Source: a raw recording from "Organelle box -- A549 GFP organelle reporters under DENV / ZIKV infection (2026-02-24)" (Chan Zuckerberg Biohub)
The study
Live A549 human lung adenocarcinoma cells, each well carrying one GFP-tagged organelle marker, were imaged in 3D every 6 h on a spinning-disk confocal, in two uninfected wells, one Dengue-infected well and one Zika-infected well per marker. Filming began a few hours after virus was added to the infected wells; no dose is given.

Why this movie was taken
It is one of 17 uninfected fields (wells A2, B2) collected for comparison with 9 Dengue and 9 Zika fields of the same marker; it was not chosen for what it shows. Left panel: GFP-tagged TOMM70, marking the mitochondrial outer membrane, as a maximum projection that may not span the whole cell depth; gamma 0.7, fixed contrast, bright parts can saturate. Right panel: label-free phase of the same field, one plane. 0.352 µm per pixel. Only 4 frames, at 0, 6, 12 and 18 h after the first, so cells can move, divide or detach unseen between them. No correction for bleaching, drift or focus. Fields of one well may overlap and are not independent replicates.

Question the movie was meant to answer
Without virus, what do the mitochondrial marker and the cells look like over 18 h, and does anything change, as a baseline for the infected wells?

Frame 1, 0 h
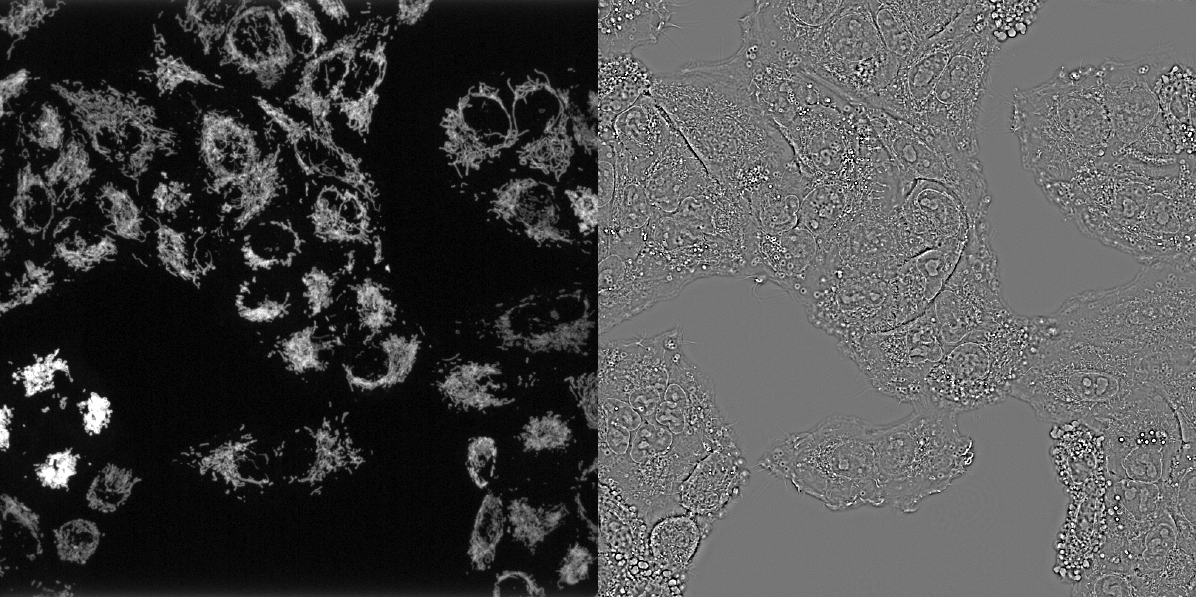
These A549 cells carry GFP on TOMM70, an outer-membrane receptor that accepts chaperone-bound precursor proteins for import, so the signal outlines mitochondria but does not report their membrane potential or respiration. From other work, fusion by mitofusins and OPA1 and fission by DRP1 continually reshape this network, while microtubules spread it through the cell. TOMM70 also takes part in MAVS antiviral signalling [PMC7583919]; dengue protease cleaves mitofusins [PMC4696832] and Zika fragments mitochondria in neural cells [PMC7785723], so this uninfected field shows how much variation arises without virus.

The cells are growing as a loosely joined epithelial sheet, with open substrate over roughly a quarter of the field. A thin lamella already ties a two-cell island to the central cells, and most cells look healthy and attached. Their mitochondria are mainly threads and short rods gathered around or to one side of the nucleus, leaving it as a dark hole, with only scattered pieces reaching the thin cell margins. Cells already differ: a pair beside the upper gap has long, sparse, curving tubules, while a small group has far brighter, compact clumps of thick, short mitochondria. That group's nuclei crowd together, with the mitochondria lying mostly on their outer sides. These neighbours may be sister cells expressing more TOMM70-GFP, and overexpression might cluster mitochondria, but saturation exaggerates their thickness and stress is possible.

Some cells at the margins are raised and poorly spread. Two joined ones are studded with refractile beads that bulge beyond the cell outline, so many are probably surface blebs, though lipid droplets or other vesicles may lie among them.

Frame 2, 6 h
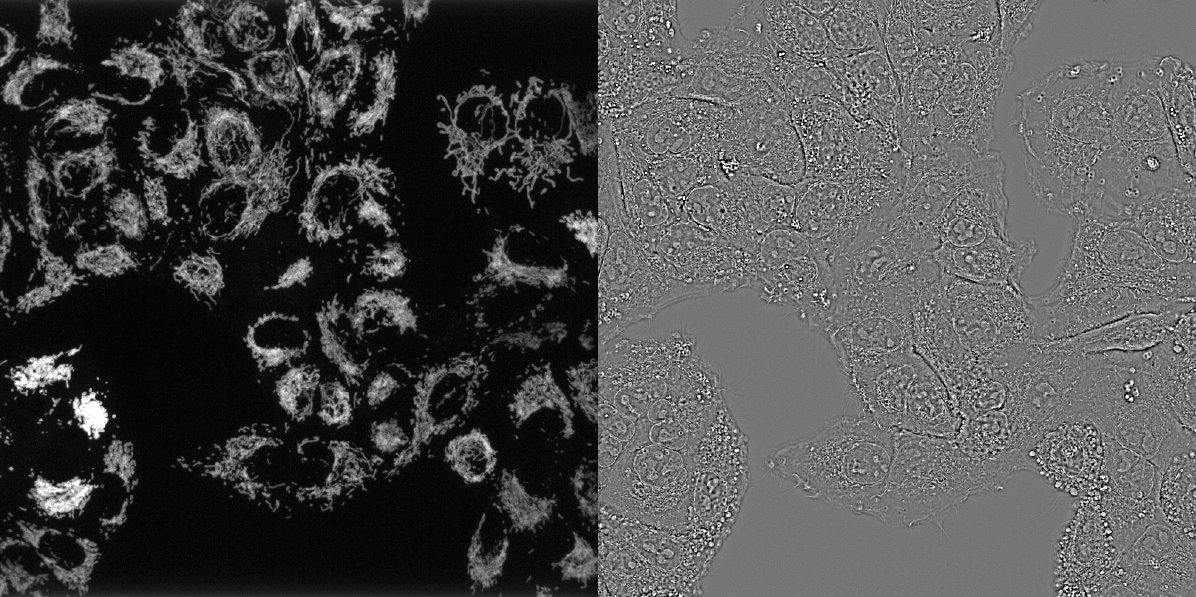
The cells are flattening and advancing as a living epithelial sheet, and their mitochondria are being repositioned with them. Open substrate has fallen from about 23% to 15% of the field. The thin bridge between the central cells and the two-cell island below has become a broad contact, and the central cells have also widened their junction with the cells beyond. Mitochondria still surround or cap nuclei; some individual cells have wider rings or crescents, probably as microtubule transport adjusts to changing shape, but the typical footprint of a cell's mitochondria is unchanged. In the pair near the upper gap, branched tubules reach further from the nuclei, so fusion may be favoured there, though flattening could also expose them. Traced tubules are only slightly longer, about 4.0 against 3.5 µm on average. A dim cell nearby has only short, scattered pieces, and a raised, spindle-shaped cell lies beside it, so there is no field-wide shift toward elongation or spreading.

Two of the very bright cells have loosened their clumps into broader masses, which argues against irreversible collapse, while the one between them stays dense. Raised cells at the margins are spreading: two rounded cells below the bright group have flattened and opened their networks, and the upper of the two beaded cells has broadened its narrow loop into a wide ring. Its beads and raised shape therefore did not mark imminent death, and fit blebs on a respreading cell. Two adjacent compact rings in the central sheet, each beside a nucleus, could be recent daughters, but no division was captured.

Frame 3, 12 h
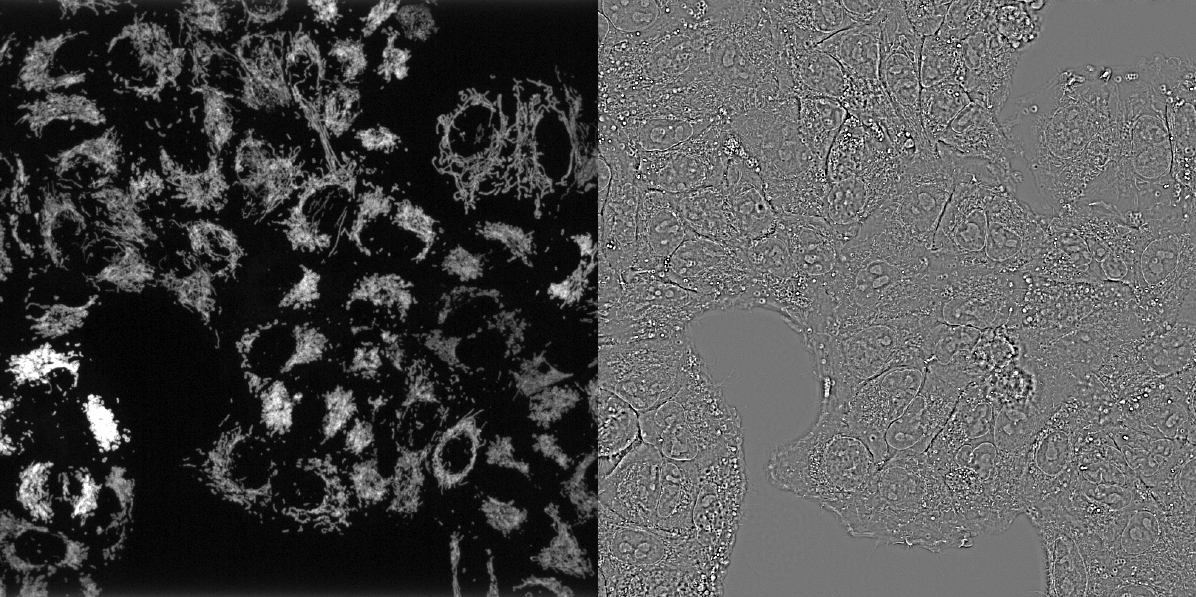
The epithelial sheet is closing its gaps as cells spread, migrate and probably proliferate. Open substrate is down to about 10% of the field, from 15%, while the number of distinguishable mitochondrial masses rises from about 51 to 59. The upper sheet has broadened its contact with the very bright cells' island, the lower edge of the gap near the long-tubule pair has filled, and the lower pair has advanced its margin. In the central sheet several cells now have small caps of mitochondria beside their nuclei, probably because each has less room. The typical mass is only slightly smaller, and mitochondria within the masses are no more tightly packed than before, so this is crowding of cells rather than collapse of networks.

One very bright crescent is now two facing arcs of similar brightness, each beside its own nucleus, most simply two daughters sharing inherited mitochondria and marker, though migration of a bright neighbour is possible. At the edge of the field another bright-group cell has rounded up into a thick, refractile outline about 22 µm across. It shows no nuclear outline, and bright mitochondrial pieces lie around its rim, so it is probably in or near mitosis, although it is cut by the field edge and its chromosomes cannot be resolved. A third bright cell keeps a dense clump of short, thick mitochondria, so this state can persist while the cell stays attached.

The tubules of the pair beside the upper gap are not clearly longer than at 6 h, but more of them now run side by side along the cells, as alignment on microtubules in narrowing cells would produce. The beaded margin cell has flattened, lost its beads and spread long threads around its nucleus. Two rough, granular bodies in the central sheet still have marker-positive mitochondria where they lie; they may be rounding, dying or extruding cells, but their fate is unclear.

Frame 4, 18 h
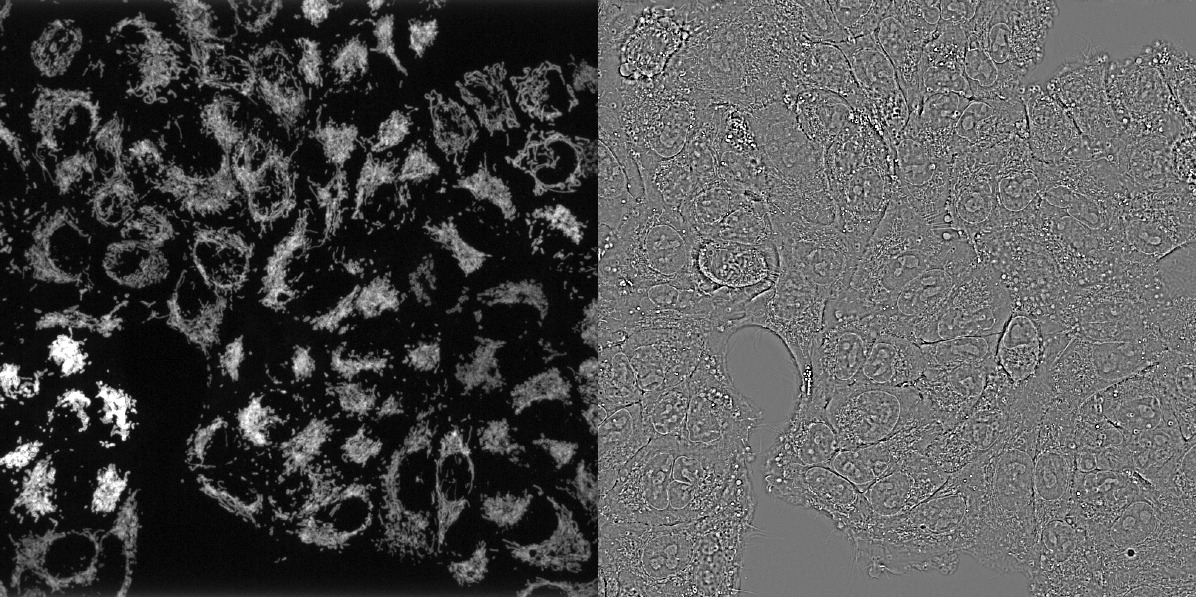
The uninfected sheet keeps spreading and probably proliferating: open substrate is now about 5% of the field and distinguishable mitochondrial masses number about 66, against 59 at 12 h. The very bright island and the central sheet have advanced toward each other, leaving a small pocket and a narrow channel between them, and the long-tubule pair's island has joined the upper sheet along most of the former gap.

Where that pair lay, four smaller cells now hold the same sparse, thick, curving type of tubule, unlike the denser networks next to them. Each contains about 165 to 190 µm of traced mitochondria, roughly half the amount per cell in the earlier pair, as expected if both cells divided and shared their mitochondria, though neighbours may have migrated in. The networks are smaller, but individual tubules are about as long as before, averaging 3.6 against 3.8 µm. Any fission by DRP1 during mitosis would therefore have been reversed by now; none was seen.

The dense bright clump is similarly replaced by a bright arc and a broken mass, each beside its own nucleus, probably daughters. Two bright masses also lie near where the rounded edge cell was, as its completed division would leave, although the field edge prevents tracking. The two facing arcs have moved further apart, but their nuclei still abut with no clear border, so separate cells and one binucleate cell both remain possible.

The two granular bodies have gone from their former place; a raised cell about 10 µm away could be one of them. It has a clear nuclear outline with a compact cap of mitochondria below it, which argues against metaphase. A second raised cell has threads around an off-centre hole, and a third, granular and blebbed, keeps a ring of short threads. None has lost its mitochondria, which argues against advanced death but not early extrusion. Overall, the baseline includes large, cell-specific changes in mitochondrial shape without field-wide fragmentation.

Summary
Mitochondria in these A549 cells form networks whose shape reflects fusion, fission, microtubule transport and the cell's own shape; TOMM70-GFP outlines them without reporting their function. At 0 h the cells form a loosely joined sheet with large gaps, some margin cells are raised and beaded, and threads and short rods lie around or beside the nuclei. The sheet then closes steadily: open substrate falls from about 23% to 15, 10 and 5% at 6, 12 and 18 h, as margin cells flatten and a thin bridge to the two-cell island becomes a broad contact. Distinguishable mitochondrial masses rise from about 44 to 51, 59 and 66. One pair's tubules reach further by 6 h and run more in parallel by 12 h; four smaller cells with the same type of tubule, each holding about half as much, occupy its place at 18 h. The bright group goes from about three full cells to about six or seven bright masses, probably through division. One of its cells, cut by the field edge, is rounded without a nuclear outline at 12 h, probably in or near mitosis, and two bright masses lie near there at 18 h.

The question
The movie answers it partly. Without virus, most cells stay attached, spread, fill gaps and probably multiply, and most mitochondria remain threads or short rods around nuclei. What changes is cell crowding: the typical mitochondrial footprint shrinks modestly, from about 277 to 233 µm², while the packing of mitochondria within it, traced tubule length and marker brightness stay nearly constant. There is thus no field-wide fragmentation or obvious loss of marker. Three other uninfected fields, two of them in the second well, also close their gaps and gain mitochondrial masses, with steady packing and brightness. Rounded, beaded, clumped or long-tubuled cells are therefore not by themselves evidence of infection. Infected wells should be compared at matched time and density, with very bright cells analysed separately. The 6 h gaps, saturation, projection depth and possible overlap of fields prevent secure cell tracking and rates.

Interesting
1. Very bright cells stay neighbours as their number rises, and many keep thick, clumped mitochondria on the outer side of crowded nuclei. This suggests a heritable high-TOMM70-GFP state, with overexpression perhaps causing the clumping. Clonality is fairly likely, causation uncertain. Sorting cells by GFP level, lineage tracking and an independent mitochondrial dye would test both.

2. The pair's distinctive tubules seem to pass to four smaller cells at about half the mitochondrial length each, so daughters may inherit a parent's network style as well as its mitochondria. From other work, mitochondria hyperfuse at G1/S and fragment at mitosis [PMC4441460]; any mitotic fragmentation here was reversed within 6 h and unseen. Confidence is low to moderate, with one pair and migration possible. Imaging every 10 minutes with a FUCCI cell-cycle reporter, with and without DRP1 inhibition, would test it.

3. Beaded cells at the sheet margins at 0 and 6 h flatten and lose their beads by 12 h, and at least one apparently survives with long mitochondrial threads. The beads bulge beyond the outline, so blebs on respreading cells fit better than secretion of lamellar bodies. In other A549 cultures lamellar bodies were absent at 11 days and present at 21 days of differentiation [PMC5085087]; the culture age here is not given, and lipid droplets may contribute. Confidence is moderate. A membrane dye, a neutral-lipid dye and ABCA3 labelling during phase z-stacks would separate these.

